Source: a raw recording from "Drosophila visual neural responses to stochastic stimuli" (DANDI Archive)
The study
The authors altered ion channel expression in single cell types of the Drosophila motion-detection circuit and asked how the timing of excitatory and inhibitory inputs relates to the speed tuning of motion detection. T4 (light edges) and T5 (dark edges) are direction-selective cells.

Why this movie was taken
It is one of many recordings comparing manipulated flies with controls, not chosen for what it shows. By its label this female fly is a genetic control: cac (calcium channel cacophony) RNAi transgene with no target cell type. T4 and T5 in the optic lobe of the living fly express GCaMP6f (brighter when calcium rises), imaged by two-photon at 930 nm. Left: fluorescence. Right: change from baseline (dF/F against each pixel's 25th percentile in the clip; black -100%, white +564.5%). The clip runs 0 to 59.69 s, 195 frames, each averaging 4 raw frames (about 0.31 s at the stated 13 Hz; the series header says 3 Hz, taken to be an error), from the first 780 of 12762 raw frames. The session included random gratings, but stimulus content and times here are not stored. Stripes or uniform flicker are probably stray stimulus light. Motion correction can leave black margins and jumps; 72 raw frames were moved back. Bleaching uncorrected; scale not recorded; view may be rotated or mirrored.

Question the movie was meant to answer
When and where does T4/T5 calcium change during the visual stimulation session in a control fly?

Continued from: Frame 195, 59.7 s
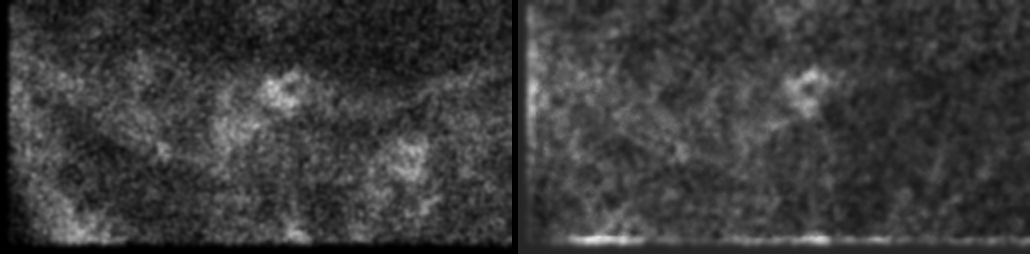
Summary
T4 and T5 compare excitatory and inhibitory inputs from neighbouring points of the eye. In other work, preferred-direction motion depolarizes them, and calcium enters through voltage-gated channels. With no target cell type for the cac RNAi, this circuit should behave normally.

Here calcium crossed the retinotopic neuropil in four ordered sweeps of about two seconds each. The first two ran from the far side to the oblique band and field edge, at 11.1-13.2 and 23.4-25.2 s. The next two ran the opposite way, at 33.2-35.1 and 45.5-47.4 s. A compact border group was also active at 9-11.7 s, before and during the first sweep, and responded again at 58.5-59.7 s. Each group rose to about 1-3 times its baseline above rest, and often halved within about 0.3 s as calcium was cleared. Some neurites at the field edge stayed raised until about 17 s. Between sweeps most neurites were near rest, as at 30.2 and 43.4 s. The neuropil moved little during the sweeps; the large blank margins come from realignment.

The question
The movie answers when and where well. Calcium rises as travelling activity at about 11-13, 23-25, 33-35 and 45-47 s, plus local responses at 9 and 58.5 s. The 33.2-35.1 and 45.5-46.8 s sweeps are the clearest, because other labelled neurites hold their place.

The sweeps are very probably visually driven. Three other control flies respond at nearly the same times, and their sweeps reverse order at the same point. Unlabelled tissue also brightens with the first sweep of each pair and dims with the second, probably stray stimulus light. Bright and then dark edges moving one way, then the other, would explain this. That would make T4 the likelier source at 11-13 and 33-35 s, and T5 at 23-25 and 45-47 s, given their known polarity (PMC5582866), but the movie cannot identify the cells.

It cannot show the actual stimulus, speed tuning, or which signals are dendrites or terminals, and control flies say nothing about the manipulations.

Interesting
1. Sweeps come in pairs of the same order, then reverse, in step with the background light. I am confident that they are stimulus-locked, and moderately confident of the bright-edge and dark-edge reading. Aligning them with stimulus records, or imaging T4 and T5 separately, would test it.

2. Calcium lasts very differently between places. The edge group bright at 13.2 s stayed raised for several seconds, whereas border groups at 33.5-34.5 and 46.8 s fell by half within 0.3 s. Sustained drive under steady light, or slower clearance, could explain this. Confidence is low to moderate, because stray light and the field border affect the edge group. Repeated brief edges with a calcium-insensitive red marker would test it.

3. The border site with a dark or notched centre responds at 9-11.7, 34.5, 46.8 and 59.7 s, so it is a stable structure. It could be neurites surrounding an unlabelled profile, or a cell body whose nucleus excludes GCaMP6f. Confidence in its identity is low. A z-stack with nuclear and synaptic markers would decide.

